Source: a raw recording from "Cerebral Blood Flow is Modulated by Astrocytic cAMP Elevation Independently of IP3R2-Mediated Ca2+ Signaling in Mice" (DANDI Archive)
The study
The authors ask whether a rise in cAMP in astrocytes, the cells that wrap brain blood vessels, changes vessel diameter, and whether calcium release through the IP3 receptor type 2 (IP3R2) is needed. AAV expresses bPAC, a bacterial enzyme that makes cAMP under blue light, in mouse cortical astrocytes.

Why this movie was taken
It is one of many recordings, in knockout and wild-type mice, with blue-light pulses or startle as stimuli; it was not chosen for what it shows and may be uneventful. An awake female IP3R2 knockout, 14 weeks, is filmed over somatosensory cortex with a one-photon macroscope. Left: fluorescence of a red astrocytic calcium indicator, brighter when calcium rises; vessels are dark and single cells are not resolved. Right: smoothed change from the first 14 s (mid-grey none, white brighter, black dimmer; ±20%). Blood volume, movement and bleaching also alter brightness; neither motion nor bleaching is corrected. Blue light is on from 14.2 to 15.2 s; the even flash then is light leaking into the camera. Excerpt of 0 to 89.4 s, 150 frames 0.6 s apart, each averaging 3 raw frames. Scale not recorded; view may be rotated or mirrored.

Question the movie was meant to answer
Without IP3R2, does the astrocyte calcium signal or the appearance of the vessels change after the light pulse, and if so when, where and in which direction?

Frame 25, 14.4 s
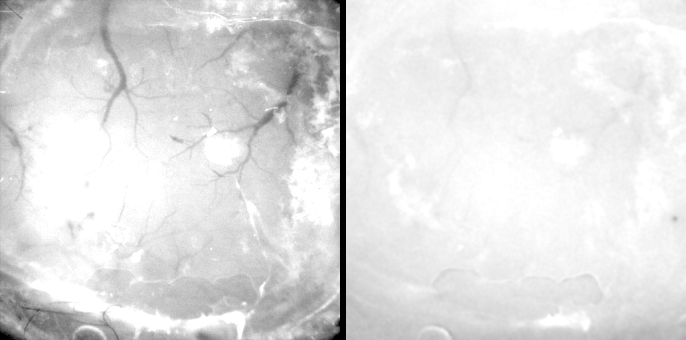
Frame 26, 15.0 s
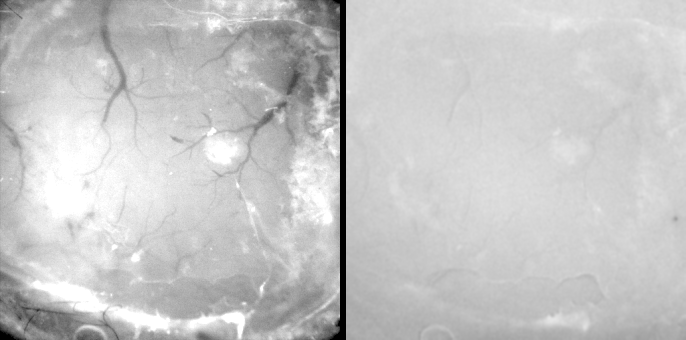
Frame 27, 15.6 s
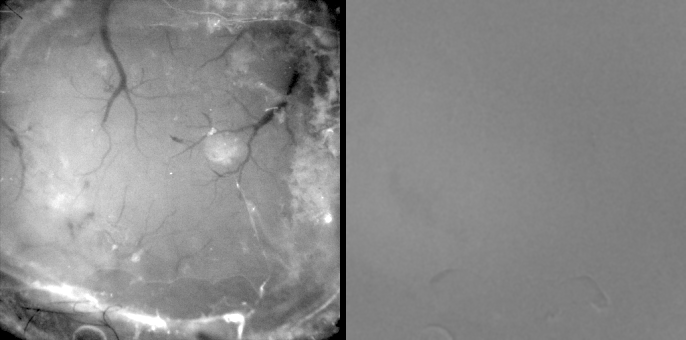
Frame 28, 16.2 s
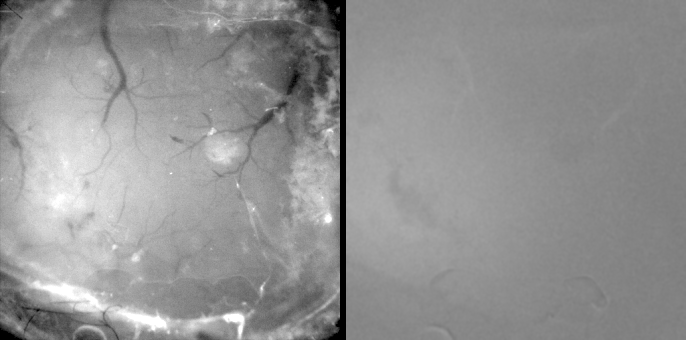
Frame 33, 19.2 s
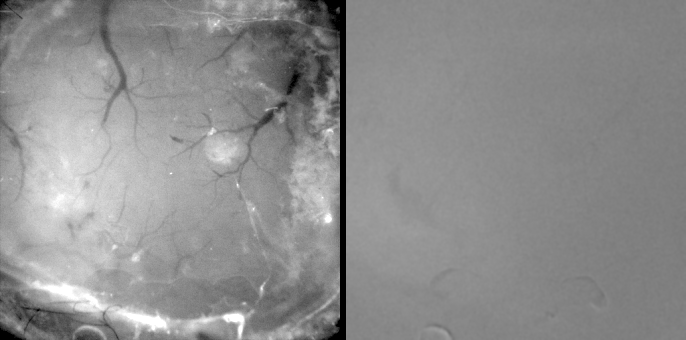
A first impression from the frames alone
One-sided brightening of the astrocyte indicator that grows after the blue light ends, in an animal without IP3R2. Seen: the cortex is almost back at baseline at 15.6 s, then brightens smoothly at 16.2 s and is still bright at 17.4 s. The notes put the peak near 16.8 s at about 7% on one side and under 2% on the other, with no travelling front. Before the light the map is nearly even. Known: IP3R2 is the main known store-release route in astrocytes, and some red indicators brighten under blue light and then decay. Inference: growth after light-off fits decaying photoswitching or leaked light poorly. A short cAMP-linked calcium entry or another release route is possible, and so is loss of tissue blood. The peak comes early and ends while cAMP is probably still raised, so calcium might follow the rise in cAMP more than its level.

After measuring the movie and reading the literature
Delayed one-sided glow follows a blue-light pulse
In four of four recordings from three mice lacking the main calcium-release channel of astrocytes, a one-second blue flash was followed by a brightening of the astrocyte calcium indicator on one side of the view that kept growing for 1 to 5 seconds after the light was off, but no control here shows that it is calcium, or that the light-driven enzyme caused it.

No control for the cause exists in this set: no mouse without bPAC, no calcium-insensitive red protein, no haemoglobin measure. What follows separates what is seen from what that leaves open.

The brightening is real. In this awake IP3R2 knockout the left side is 2% above baseline just after the light, 6.6% at 16.8 s, and near baseline by about 23 s; the right reaches 1.5%. Measured with a map taken only from other mice, the lobe grows from 3.2 to 7.1 after light-off, more than in any of 111 light-free windows, and is absent during the pulse in unclipped pixels. All places peak together, so no front is seen. The image does not move. Averaging three raw frames blurs the onset but cannot make the signal grow after 15.6 s.

It is not peculiar to this movie. The lobe appears in five of five pulse movies. It grows after light-off in four of four knockout recordings, from three mice, and in none of one wild type, where it only decays. In the two other knockout mice the growth is modest, one just equal to the largest light-free value. One wild type cannot establish a genotype difference.

The shape is weak evidence. It sits at nearly the same place in the camera frame in four mice, light-free modes share it, and the strip below the bone edge also rises, more on the left. Shared injection site, anatomy, scatter or optics could each set it.

The timing is better evidence. R-GECO1 photoswitching relaxes within about a second of light-off, and an exponential decay fits the knockouts poorly. Two recordings of one mouse with about equal leak differ 1.7-fold. Pial vessels in this mouse do not constrict; in other movies they brighten slightly more than tissue, by at most 0.9%, and capillary blood was not measured. That mouse's startle session shows only small, even events. Light alone gave no astrocyte calcium rise in naive mice elsewhere.

My best reading, about 40%, is a light-evoked calcium rise by a route other than IP3R2; photoswitching and blood remain at about 20% each. A link to cAMP, and to its rate of rise, is untested.

The source paper could not be read and probably plots the average knockout trace. The nearest paper opened is the delayed Gq-driven astrocyte calcium of PMC10487464. What may be new is only a similar delay after a bPAC pulse without IP3R2. The same pulse in knockouts without bPAC would decide it.

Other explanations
(a) Indicator photoswitching alone, about 22%. For: the indicator is unnamed; mApple-based red indicators brighten without calcium after blue light (PMC4846379, PMC3586699, opened); the wild type's prompt decay fits, and it has a lobe during the pulse (2.3). Against: R-GECO1 relaxes from light-off in about 0.6-1 s, while 4 of 4 knockout recordings grow for 1-5 s and last to about 23 s; 1.7-fold difference at equal leak. The kinetics of the real indicator under this excitation are unknown.
(b) Change in tissue blood, about 18%. For: the lobe-like light-free modes include vessels, and brightness later falls below baseline. Pial vessels against adjacent tissue: in both recordings of the main mouse left vessels become relatively darker (to -1.1% and -0.9%; pre-light sd 0.36 and 0.25), which is dilation if anything and the wrong sign; but in other2 (right side, up to +0.9%, pre-light sd 0.55), other3 (right, +0.35%) and the wild type (left, up to +0.5%) vessels brighten slightly more than tissue, which is the right sign though much smaller than the lobe. Capillary blood was not measured.
(c) Response to blue light itself, or to seeing the flash, without bPAC, about 12%. Against: no astrocyte calcium rise to light in naive mice (-4 +/- 1%, PMC5290324); small, even startle-session events (startle times not stored). Untested here.
(d) Lamp, stray light, motion or processing, about 8%. For: camera-fixed position and left-weighted rise below the bone edge. Against: leak is even, shift at most 0.06 px across the pulse movies, growth varies between two recordings of one mouse.

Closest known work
Nearest: PMC10487464 (opened): Opto-alpha1AR with 1 s of blue light raises endfoot calcium by 12 +/- 5% with a latency of several seconds; similar delay and size, but Gq-driven, not cAMP-driven and not in knockouts. What is left as new is only a delayed rise after a bPAC pulse without IP3R2, if it is calcium. PMC3586699 (opened): 1 s of blue light brightens calcium-free R-GECO1 with no calcium change; same pulse and sign, but it decays from light-off in about 0.6-1 s. PMC4846379 (opened): jRGECO1a photoswitches, jRCaMP1a does not. PMC5290324 (opened): blue light in naive mice dilates vessels with no astrocyte calcium rise. PMC12554215 (opened): a red-light cyclase in astrocytes gives synaptic potentiation without IP3R2 and raises blood flow; no calcium imaging in the passages read. PMC4468581 (opened): ChR2 in astrocytes raises blood flow at about 0.7 s. PMC13355343 (opened): calcium-cAMP crosstalk, mainly calcium driving cAMP. PMC6981284 (opened): astrocyte calcium and cAMP have different time scales to noradrenaline. All were read in passages, not in full.

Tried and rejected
Circular map: repeated with a map from other mice and with plain left-minus-right; growth holds in 4 of 4 knockout recordings. Clipping of the flash: repeated on unclipped pixels; the main movie's lobe is still absent during the pulse. An earlier test of growth over a fixed 3 frames was above noise in 2 of 4 knockout recordings only (both of the main mouse), because the other two mice peak later. Motion: rejected. Front: none. Leak shape: even. Pial constriction in the main mouse: not seen; small opposite-sign vessel changes in other movies are listed under rivals. Startle-like arousal: not seen in that mouse's startle movie. Uniqueness to this movie: rejected. Map specific to the stimulus: rejected, light-free modes share it (|r| up to 0.93 in pulse movies; 0.94 for a mode with 4% of variance in the startle movie). Signal confined to cortex: not supported, the strip below the bone edge rises too. Bright patch as additive background: inconclusive, partly clipped.

